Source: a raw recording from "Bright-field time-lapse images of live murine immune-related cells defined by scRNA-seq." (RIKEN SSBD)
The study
The depositors filmed single live mouse cells in bright field, then isolated each with an automated cell picker and profiled it by single-cell RNA sequencing, which gave its type. One set covers three cell lines (T cell, leukemia, hematopoietic progenitor), apparently imaged as a mixture (inferred from the file name); another covers primary blood CD4+ T, CD8+ T and B cells.

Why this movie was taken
It is one recording of many in a collection pairing label-free movies with sequencing-based identity, and was not chosen for any event. This cell was assigned to the hematopoietic progenitor line. No treatment or control is recorded; medium, temperature and substrate are unknown. Nikon Ti2-E, 20x objective, one focal plane, 30 frames, 1 min apart, 0 to 29 min. Grey levels are optical contrast and depend on focus; there is no marker. The field is a 32 x 32 µm crop, enlarged 4x to 0.08 µm per pixel with one fixed contrast; no frames were dropped or averaged. The crop appears re-centred on the cell (inferred), so travel across the dish cannot be read.

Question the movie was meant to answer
What do the shape, outline and internal texture of a live cell of this type look like over 29 min, and do they change?

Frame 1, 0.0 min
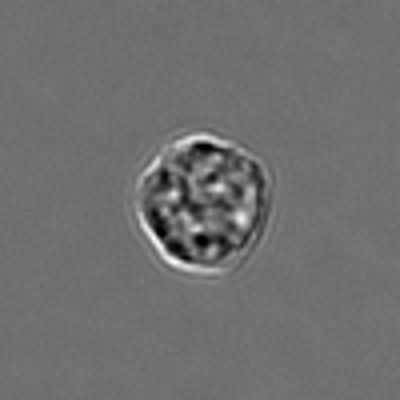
This is a single mouse blood progenitor, a suspension-type cell from a line later identified by its RNA. Progenitor cells of this kind typically carry a large nucleus in a thin shell of cytoplasm packed with ribosomes, mitochondria and vesicles. Beneath the membrane, an actin-myosin cortex pulls inward against internal pressure, rounding the cell when it is not gripping a surface; local changes in cortical tension or actin assembly can push out blebs, ruffles or a leading edge. The half hour ahead tests how far this unstimulated cell remodels its outline and interior, with no marker to name its parts.

The cell is now compact and nearly round, about 10–11 µm across, with no lamella, uropod or division furrow, so it appears weakly attached and unpolarised. Its edge is continuous but slightly faceted, with shallow corners along the upper side and a thin, paler margin at the lower right, which suggests a cortex under uneven tension or low protrusions. An intact refractile border argues against lysis. The coarse mottling inside probably combines organelles, vesicles and chromatin lying over one another; no nuclear boundary can be traced, and because focus sets the contrast, individual spots cannot be assigned to organelles.

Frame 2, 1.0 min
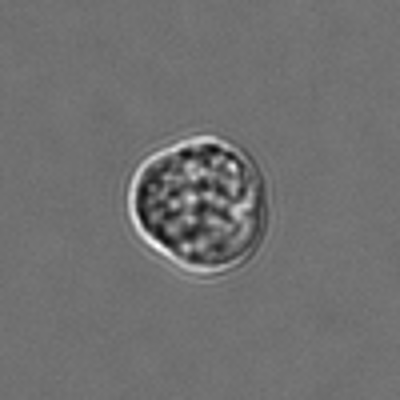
The progenitor is reshaping its surface within a minute without growing noticeably or committing to a direction. The shallow corners on its upper left have given way to a smooth, broad bulge on the left, while the flank just below has become straighter, leaving the cell bluntly lopsided. Probably the actin-myosin cortex has slackened on one side and held or tightened beside it, letting internal pressure move cytoplasm into the softer part. The rim stays continuous, and there is no thin sheet or narrow tail to mark crawling.

The thin margin at the lower right has mostly filled in, and a paler, smoother zone now lies along the right side, which fits a short-lived, organelle-poor protrusion. The mottling inside is finer, and its spots cannot be matched to earlier ones. Organelles may have been stirred, but a loosely attached cell that rolled, or a small focus shift, could also renew the texture and some of the outline.

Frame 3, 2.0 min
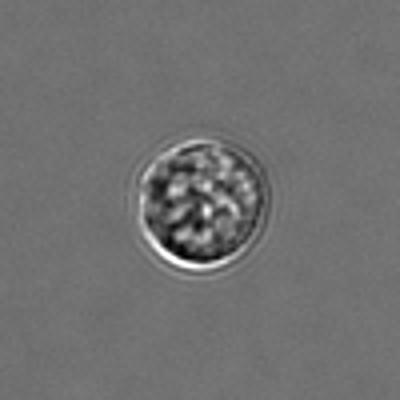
The progenitor has pulled its bulge back in and rounded up, so the lopsided shape of a minute ago was a brief excursion and not the start of polarity. The left side has retracted, the straight flank below it is convex again, and the outline is close to a circle about 10 µm across, with only a slight flattening at the upper left. Probably myosin contraction and renewed actin restored even tension around the cortex, as in the recovery phase of blebs in other cells. The slightly smaller profile fits a flattened or bulging cell becoming more spherical at constant volume, though rolling or a focus shift could contribute, so water loss need not be invoked.

The smooth zone along the right side now holds mottled material almost to the rim, consistent with organelles re-entering a withdrawn or refilled protrusion. The interior is coarser again, and its spots still cannot be followed individually.

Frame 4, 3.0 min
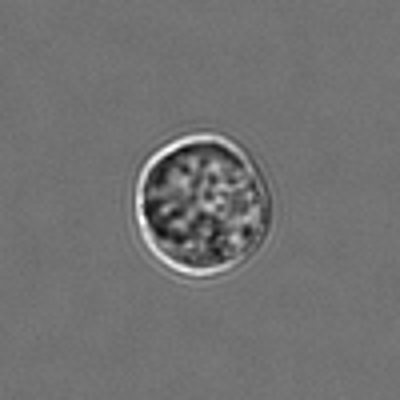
The progenitor has left its near-circular shape again and now bulges on the side opposite the 1-minute bulge, so its surface unrest has no fixed direction. The right side comes to a blunt corner below a newly straightened upper right flank, and a narrow, smooth margin there separates the mottled interior from the outer edge. This fits a low, organelle-poor protrusion, probably where the cortex has yielded to internal pressure or where new actin is pushing the membrane. One frame cannot separate these, and a loosely held cell turning could also present a different profile.

The outline is wider, about 11 µm, but the border has thickened around most of the cell, so a change in focus or cell height probably accounts for part of this; swelling is not established. The interior is finer-grained again, as it was at 1 minute, which makes changing focus or orientation a stronger rival to organelle stirring.

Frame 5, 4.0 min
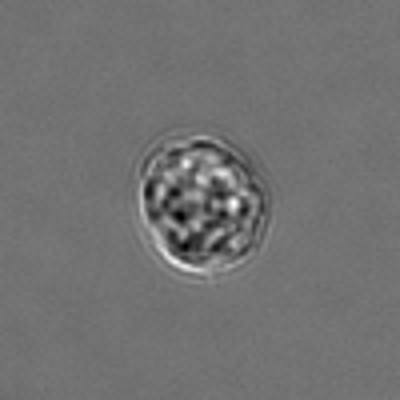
The progenitor has drawn in its right-hand bulge and is now slightly oval, about 10 by 11 µm, with flattened upper right and lower left flanks, so this protrusion, seen in one frame only, lasted less than two minutes. That is within the range of blebs in other cells, which swell for 10–30 s and retract over 1–2 min [PMC4632591], though it does not rule out a ruffle. A small new shoulder sits on the right, below a shallow notch, and double contours run along the upper left and right edges. These fit low ruffles, folds or small blebs overlapping the cell body at different heights, probably from patchy actin assembly or cortical tension. A faint nick at the lower edge might be a fine membrane projection, but is too slight to call.

The border is bright only at the lower left, yet the cell keeps its dense contents and a traceable outline, which argues against lysis. The interior is coarse again, with stronger spots. Because texture has alternated between coarse and fine each minute, changing focus or cell height probably explains much of it, and perhaps some of the apparent shrinkage too.

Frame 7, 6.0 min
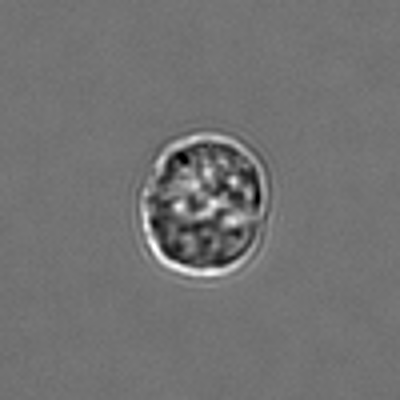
The progenitor briefly became more lobed, then smoothed into an oval about 10 by 11.5 µm, so its surface unrest continues without setting up a lasting front or rear. At 5 minutes the upper right flank swelled into a rounded lobe between two shallow notches, while the left side came to a blunt corner. By 6 minutes the lobe had merged into a smoother contour, leaving a slight dent at the upper left and a small notch on the right. Probably weak cortical patches yielded and were pulled taut again, although a turning cell could bring different folds into profile. These shallow indentations are not a convincing division furrow.

The faint nick along the lower edge was gone within a minute, so it gives no evidence of a persistent projection. The interior is coarse again, now with a bright, nearly complete border, whereas at 4 minutes coarse texture accompanied a thin one. A simple focus shift therefore does not explain both features, leaving room for rotation or organelle movement.

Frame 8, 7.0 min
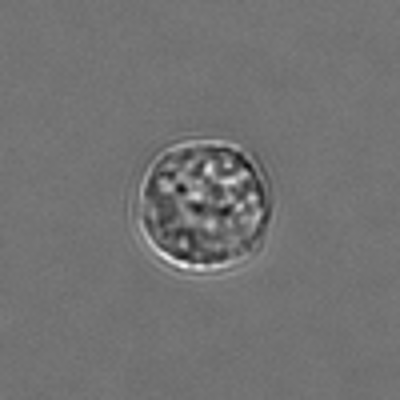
The progenitor has rounded up again, losing its oval form within a minute for a near-circle about 10 µm across. The upper left dent and the right-hand notch have both smoothed out. A cytokinetic furrow would normally persist and deepen, so the notch's loss further supports reading it as a passing surface fold. Probably the actin-myosin cortex has evened out its tension, as at 2 minutes, though an oval cell rolling to show its rounder profile would look similar.

The rounding is not quite complete: the right flank is bluntly angled, and a narrow, paler margin lies outside the mottled interior at the lower right, fitting a low fold or organelle-poor protrusion. The profile is slightly smaller, but the border has also thinned except at the lower left, so volume loss is not established. The interior is finer-grained, and none of its spots can be matched securely to those a minute ago; focus, rotation and organelle movement all remain possible.

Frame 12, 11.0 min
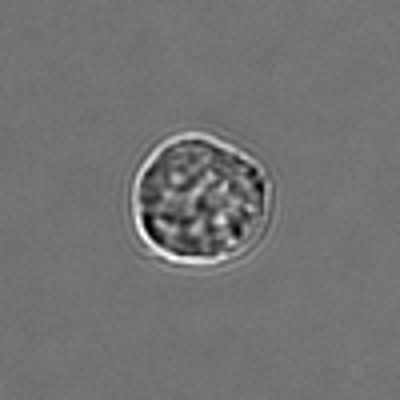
The progenitor keeps remodelling its surface without polarising, and it briefly carried a small knob. At 8 minutes it was bluntly pointed on the left, with a smooth, lens-shaped zone under the upper right edge. By 9 minutes it had rounded up. At 10 minutes a granular knob, about 1–2 µm across, sat on the lower left border, while a smooth crescent lined the right side. By 11 minutes the knob was gone, leaving at most a faint trace, and the upper right flank had straightened above a blunt corner.

The knob could be a short-lived bleb or membrane tuft pulled back by the cortex, or a vesicle or debris that touched the cell and drifted off or rolled out of view. The smooth zones fit low, organelle-poor protrusions on a side that has shown them repeatedly, hinting at a recurrently softer cortex there, though rolling weakens that idea. The cell measured about 10 µm across when rounded at 9 minutes and about 10.5 µm at 10 and 11, so it is not growing and the small swings follow its changes of shape and focus.

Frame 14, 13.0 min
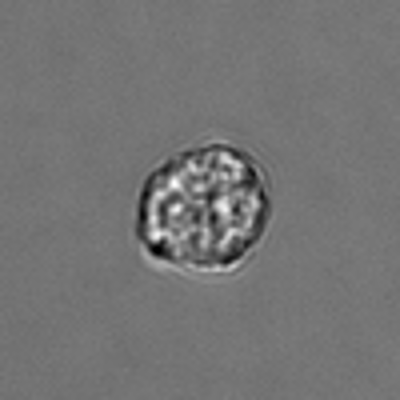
The progenitor pulled its blunt corner back in and then roughened again, still without forming a lasting front or rear. By 12 minutes the straight upper right flank had rounded out, leaving a nearly circular profile, probably because cortical tension had evened out. By 13 minutes the outline is faceted, with a flatter upper left side and blunt corners on the right and lower left, so the even state again lasted only about a minute.

A small, pale swelling now lies outside the lower left border, beside a dark spot. It is close to the site of the 10-minute knob, where a faint trace at 11 minutes and a small break in the border at 12 minutes also lay. The knob may therefore not have vanished, as I suggested, but flattened or moved out of focus; a membrane fold or small bleb fits better than drifting debris, though a new protrusion is possible.

The rim has turned mostly dark and the mottling stronger, pointing to changed focus or cell height, so the slightly smaller profile is not evidence of shrinkage.

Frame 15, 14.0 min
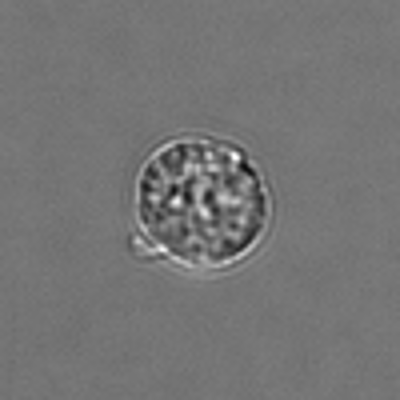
The progenitor has rounded up while a small appendage now stands clear of its lower left border, so the cortex has evened out over most of the surface but not at this spot. The facets have smoothed into a near-circle about 10.5–11 µm across, and the pale swelling seen a minute ago has given way to a looped knob roughly 2 µm long, joined at a bright point. The main border continues beneath it, which fits a narrow-necked bleb or membrane tuft, though an attached vesicle or debris would look similar.

Its return near the site of the 10-minute knob strengthens the case for one persistent or recurring surface structure, and makes large in-plane rotation between those moments less likely. Tail-like anchoring is possible, but nothing else marks a rear.

A slight dent with a dark patch at the upper right may be a fold. The border is bright again and the mottling finer, so changed focus or height probably explains much of the apparent regain in size.

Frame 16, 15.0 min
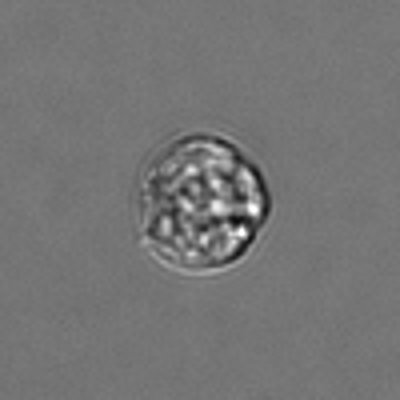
The progenitor has bulged again on its right side, while the appendage opposite has shrunk or slipped from view. A low, blunt lobe now fills the right flank between two shallow notches. The upper notch lies close to the dent seen a minute ago, so that fold may have persisted as the cortex beside it yielded to internal pressure. A short dark band runs inward from the lower notch, probably a crease or a gap between organelles; it is one-sided and does not cross the cell, so it is not a convincing division furrow.

Only a faint pale spot at a slight corner remains near the knob's site. The knob may have been pulled in, folded against the surface or tilted out of focus; loss of attached debris is also possible.

The border is dark above and on the right but faint on the left, and the mottling is coarser, so cell tilt or height has probably changed too. At about 10 by 11 µm, neither growth nor shrinkage is established.

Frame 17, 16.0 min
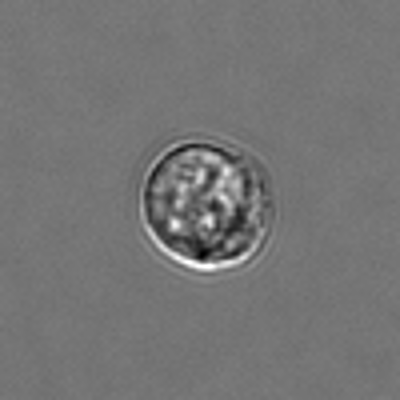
The progenitor has lost its right-hand lobe and rounded to about 10–10.5 µm across, so this bulge was as brief as the earlier ones. Both notches are gone, and the dark band running in from the lower one no longer reaches the border as a crease, which weakens any reading of it as a furrow. Probably the cortex pulled the lobe back, although part of it may have flattened or turned out of profile: a pale, nearly smooth margin now lies outside the mottled interior on the upper right, where the dark border stops short. That fits a low, organelle-poor protrusion on the side that has shown them before.

The lower left border is now smooth and continuous, with no trace of the knob. It may have been resorbed, rotated out of view or detached; its earlier disappearances and returns caution against calling it lost.

The faint stretch of border has switched from left to right, which suggests a change in tilt or height, so rolling may explain some of the rounding.

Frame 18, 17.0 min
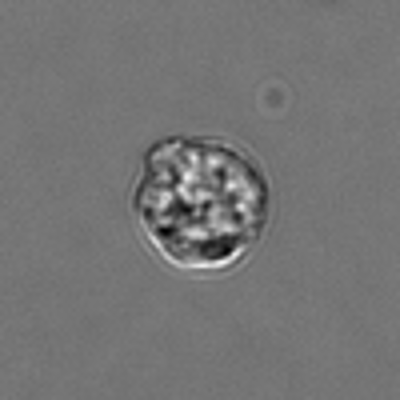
The progenitor has pushed out a new lobe at its upper left, on a flank that was smoothly rounded a minute ago. The lobe is about 4 µm wide and stands roughly 1 µm proud, set off by a clear notch below and a slight crease above. Pale, granular material fills it and merges with the cell interior, so cytoplasm has probably flowed in where the cortex weakened or came away from the membrane, as in a broad bleb. Actin-driven ruffling, or a fold turned into profile, remains possible.

Meanwhile the pale margin on the right has given way to a nearly continuous dark border, and the lower left flank has straightened. The protruding side has thus switched again, with no stable front. Overall size is still about 10–10.5 µm, favouring redistribution over swelling.

The knob has not returned. A small, defocused particle now lies clear of the cell at the upper right; its origin is unknown, but it shows that loose material is present, keeping debris a live explanation for the knob.

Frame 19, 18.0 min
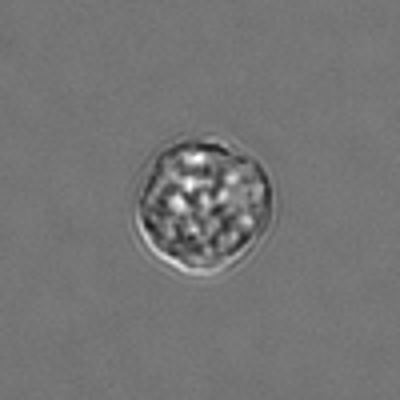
The progenitor has drawn in its upper left lobe within a minute and yielded on the opposite shoulder, so this bulge was as short-lived as the others. The lobe's notch is gone and the left flank now runs nearly straight, while a low swelling fills the right side below a shallow notch at the upper right. Probably the cortex re-formed and contracted under the old lobe as pressure found a softer patch elsewhere; a turning cell could also carry one bulge out of profile and another in.

The new swelling holds smoother, paler material with few strong spots, fitting organelle-poor cytoplasm. Its notch lies near the dent of 14 and 15 minutes, so this shoulder may be a recurring weak site, though rolling makes that tentative. The lower end has become bluntly pointed, without forming a tail.

The cell remains about 10.5 µm across, favouring redistribution over volume change. The knob is still absent, and the loose particle has left the field or the focal plane.

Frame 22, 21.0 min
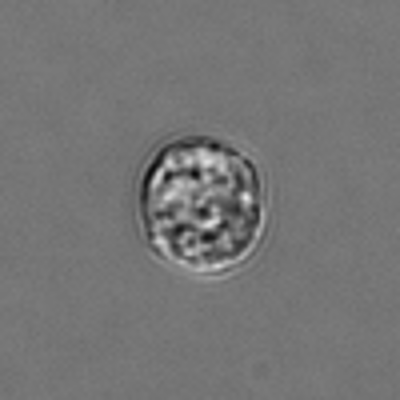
The progenitor keeps yielding at one patch of its surface after another, then tightens into a smoother oval, still without a lasting front. At 19 minutes the left side pushed out as a blunt wedge below a notch, near the flank that bulged at 17 minutes, while a pale, sparsely granular cap about 1 µm deep covered the upper right. A dark arc resembling the cell's border ran beneath that cap. In blebs of other cells the old cortex can remain at the base after the membrane lifts away, so this favours blebbing, though a fold or ruffle at another height could look alike.

By 20 minutes the wedge was gone and the left border was broken and frilled, probably membrane wrinkled by retraction, or changed height. By 21 minutes the outline is smoother, with no furrow, and is among the most elongated the cell has shown, about 10 by 11.5 µm. Since 19 minutes it has gained nearly 1 µm in length and lost about half that in width, which fits contents being redistributed along one axis, or rolling, with no need for volume loss. A bright spot near the old knob site at 20 minutes did not persist as a knob.

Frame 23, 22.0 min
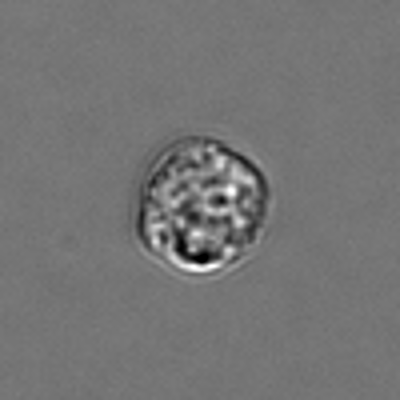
The progenitor has broken its smooth oval into a faceted shape within a minute, trading length for width: it is about half a micrometre broader, at 10.5 µm, and about as much shorter, at 11 µm. The right side and lower left now bulge to blunt shoulders, while the upper left and lower right flanks have flattened. Probably cortical tension has again become uneven and pressure has redistributed cytoplasm, though a turning cell could present this broader profile. The profile's area is nearly unchanged, which fits redistribution and gives no sign of swelling or water loss.

The lower pole now forms a blunt cap about 4–5 µm wide, with a strong bright rim outside a dark crescent. This fits a tightly curved lobe or fold at a different height, possibly a broad bleb beginning, but focus may exaggerate its contrast. Neither flank shows a furrow crossing the cell.

A pale ring around a dark spot stands out near the centre. It might be a vesicle or part of the nucleus, but it cannot be linked securely to the previous minute's spot.

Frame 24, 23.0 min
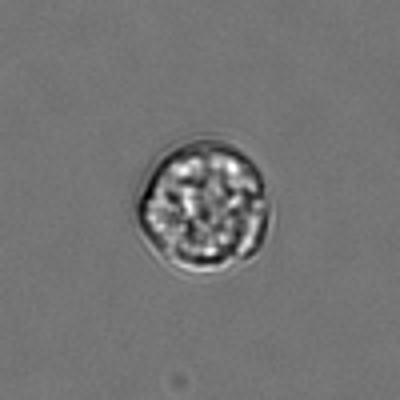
The progenitor has rounded up overall while its lower right flank, flattened a minute ago, has pushed out a crescent about 4–5 µm long and 1–1.5 µm deep. The crescent's pale, nearly smooth contents lie between an outer border and a dark inner line that roughly continues the cell's contour, with a small notch at each end. As with the 19-minute cap, this fits a shallow bleb: the membrane has probably lifted off the cortex and filled with organelle-poor cytoplasm, leaving the old cortex at its base. A ruffle or fold turned into profile could look alike.

The lower cap has flattened into the general curve, so it did not grow into the broad bleb I raised. At about 10.5 µm across, the cell shows redistribution more than swelling.

The central ring is gone and the mottling coarser beneath a darker border, so focus or rotation may have contributed, and no organelle can be followed.

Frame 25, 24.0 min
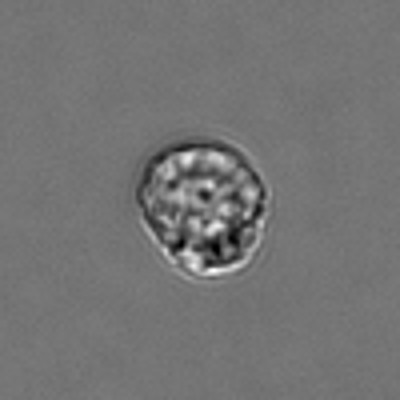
The progenitor has begun to absorb the crescent on its lower right flank, keeping a smaller remnant at the same place. The notch at its lower end has smoothed out and the bright, even band is gone; a greyer pocket about 2–3 µm long remains between the outer rim and a dark line slanting inward. This fits a shallow bleb being refilled or drawn back as new cortex forms beneath its membrane, although a fold turning out of profile could look similar.

The cell now tapers below a straightened lower left flank, with a blunt end but no tail or furrow. There, a pale patch about 1–2 µm across interrupts the dark inner arc, perhaps cytoplasm entering a new weak spot; a vesicle or fold is equally possible.

The cell measures about 10 by 11 µm, so volume change is not established. Its border is dark above and bright below, so tilt or height may exaggerate the dark patches near the lower end.

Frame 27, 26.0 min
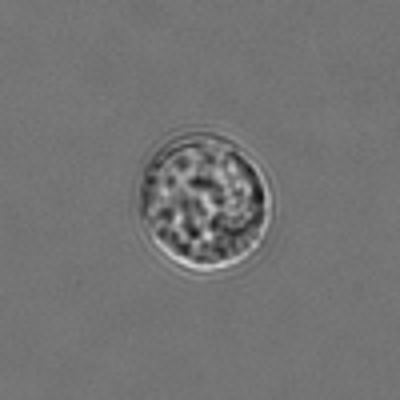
The progenitor has evened out its surface again, losing the blunt lower end within a minute and most remaining corners by the next. At 25 minutes the straight lower left flank had become convex and the pale patch there was gone, so that possible weak spot did not grow into a lobe. A faint-edged bulge lay on the right, above a blunt corner near the old crescent. By 26 minutes both had merged into a smooth, slightly oval outline, probably as cortical tension evened out, though rolling could contribute.

Beneath this calm outline, a pale crescent under 1 µm deep separates the outer edge from a dark inner arc at the top and upper left. This may be a new shallow bleb or a fold seen at another height. At the lower right, a curved dark line now encloses finer-grained material, with a granular wedge outside it; former cortex, an organelle-poor boundary or part of the nuclear edge are all possible. At about 10 by 11 µm, volume change is not established.

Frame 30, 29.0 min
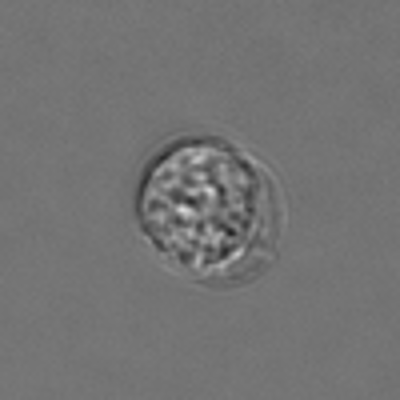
The progenitor has pushed out its largest protrusion, a clear skirt around its right and lower right sides. A faint margin showed at the lower right at 27 minutes, reached about 2 µm beyond the granular body there and below the cell at 28, and by 29 has also spread up the right flank, with its edge 2–2.5 µm out. Earlier bulges were largest when first seen and then shrank or vanished; this one grew over successive minutes, so "no lasting front" now needs softening: this side may be starting to lead, though the recording ends too soon to tell.

The skirt excludes granular material, and the body's former border remains visible at its base. A single bleb in other cells stops swelling within 10–30 s [PMC4632591], so growth over two minutes fits better with a thin, actin-driven lamella, its folds forming the faint inner ridges, or with neighbouring broad blebs added in turn and meeting at the lower right corner; bright field cannot separate these. The interior has also fallen to its lowest contrast of the recording, as it would if the cell were flattening, though focus could do the same. Early injury blebbing is also possible, but the body keeps its granular contents and border and is about 10 µm across, with no sign of lysis. The texture keeps changing without traceable organelles, and no furrow has formed.

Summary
This mouse hematopoietic progenitor stayed a compact, roughly round cell, and its surface kept yielding and recovering. In cells like this, a contractile actin-myosin cortex is known to round the body against internal pressure, while weak patches or local actin assembly let the membrane protrude. That balance probably underlies what the movie shows. Bulges appeared on different sides (left at 1 min, right at 3 and 15, upper left at 17) and most were seen in one frame only, so they lasted under two minutes, as blebs do in other cells (10–30 s to swell, 1–2 min to retract [PMC4632591]). Near-circular profiles came between them (2, 7, 9, 12, 16 min). A small knob stood out at the lower left at 10 and 14 min, with fainter traces near the same place between those times and at 15. Smooth crescents with a dark line at their base, at 19 and 23 min, suggest shallow blebs. From 27 to 29 min a clear skirt spread around the lower right and then the right, reaching 2–2.5 µm beyond the granular body. The body stayed about 10–11 µm across, with no furrow or sign of lysis. Rolling and changes in focus or height could explain some of the outline changes; the border along the left, mostly bright until 12 min, was mostly dark afterwards, so the cell's height or focus did shift.

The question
The movie answers partly. The outline is answered best: the cell is round to slightly oval, about 10–11 µm across, and it changes every minute or so between smooth (12, 26 min), faceted (0, 13 min) and lobed (5, 15 min) forms. The clearest change is the skirt at 29 min, absent at 0 min and built over 27–29 min. The interior is coarsely to finely mottled throughout, and its pattern is renewed completely each minute: successive frames match no better than distant ones, even after turning one within the plane. Another progenitor from the same plate, pressed against a neighbour, kept much of its pattern from minute to minute despite large focus changes. Spinning in the plane therefore cannot explain the loss and a small focus change alone is less likely; tumbling out of the plane, internal stirring and a larger focus change remain. No organelle or nuclear edge could be followed, and volume is not measurable from one plane. One cell cannot show what is typical of the type.

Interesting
1. The late skirt excludes granules and grew over two minutes, longer than a single bleb usually swells. It could be a first lamella as the cell attaches and polarises, blebs added in turn, or early injury. That it is a real protrusion is fairly sure; its type is not. Test: film longer with an F-actin reporter and a death dye, using interference reflection to see contact, with and without Arp2/3 or myosin inhibitors.

2. Shallow crescents at 19 and 23 min kept a dark line at their base, as if the membrane had lifted off old cortex. The right side, where the skirt later grew, protruded repeatedly, so it may be a persistently weak site. Blebbing is moderately likely; a fixed site is weakly supported, because the loss of interior pattern may mean the cell tumbles. Test: image membrane and cortex markers in 3D at intervals of a few seconds, with a surface landmark.

3. The knob's site stayed irregular from 10 to 15 min, with its base within about 1 µm of the same place at 10 and 14 min. That favours one attached structure that came in and out of view, and argues against free tumbling over those minutes. It could be a membrane tuft, a small uropod-like remnant or attached debris. Its identity is uncertain, since loose particles passed at 17 and 23 min. Test: label the membrane and image in 3D.

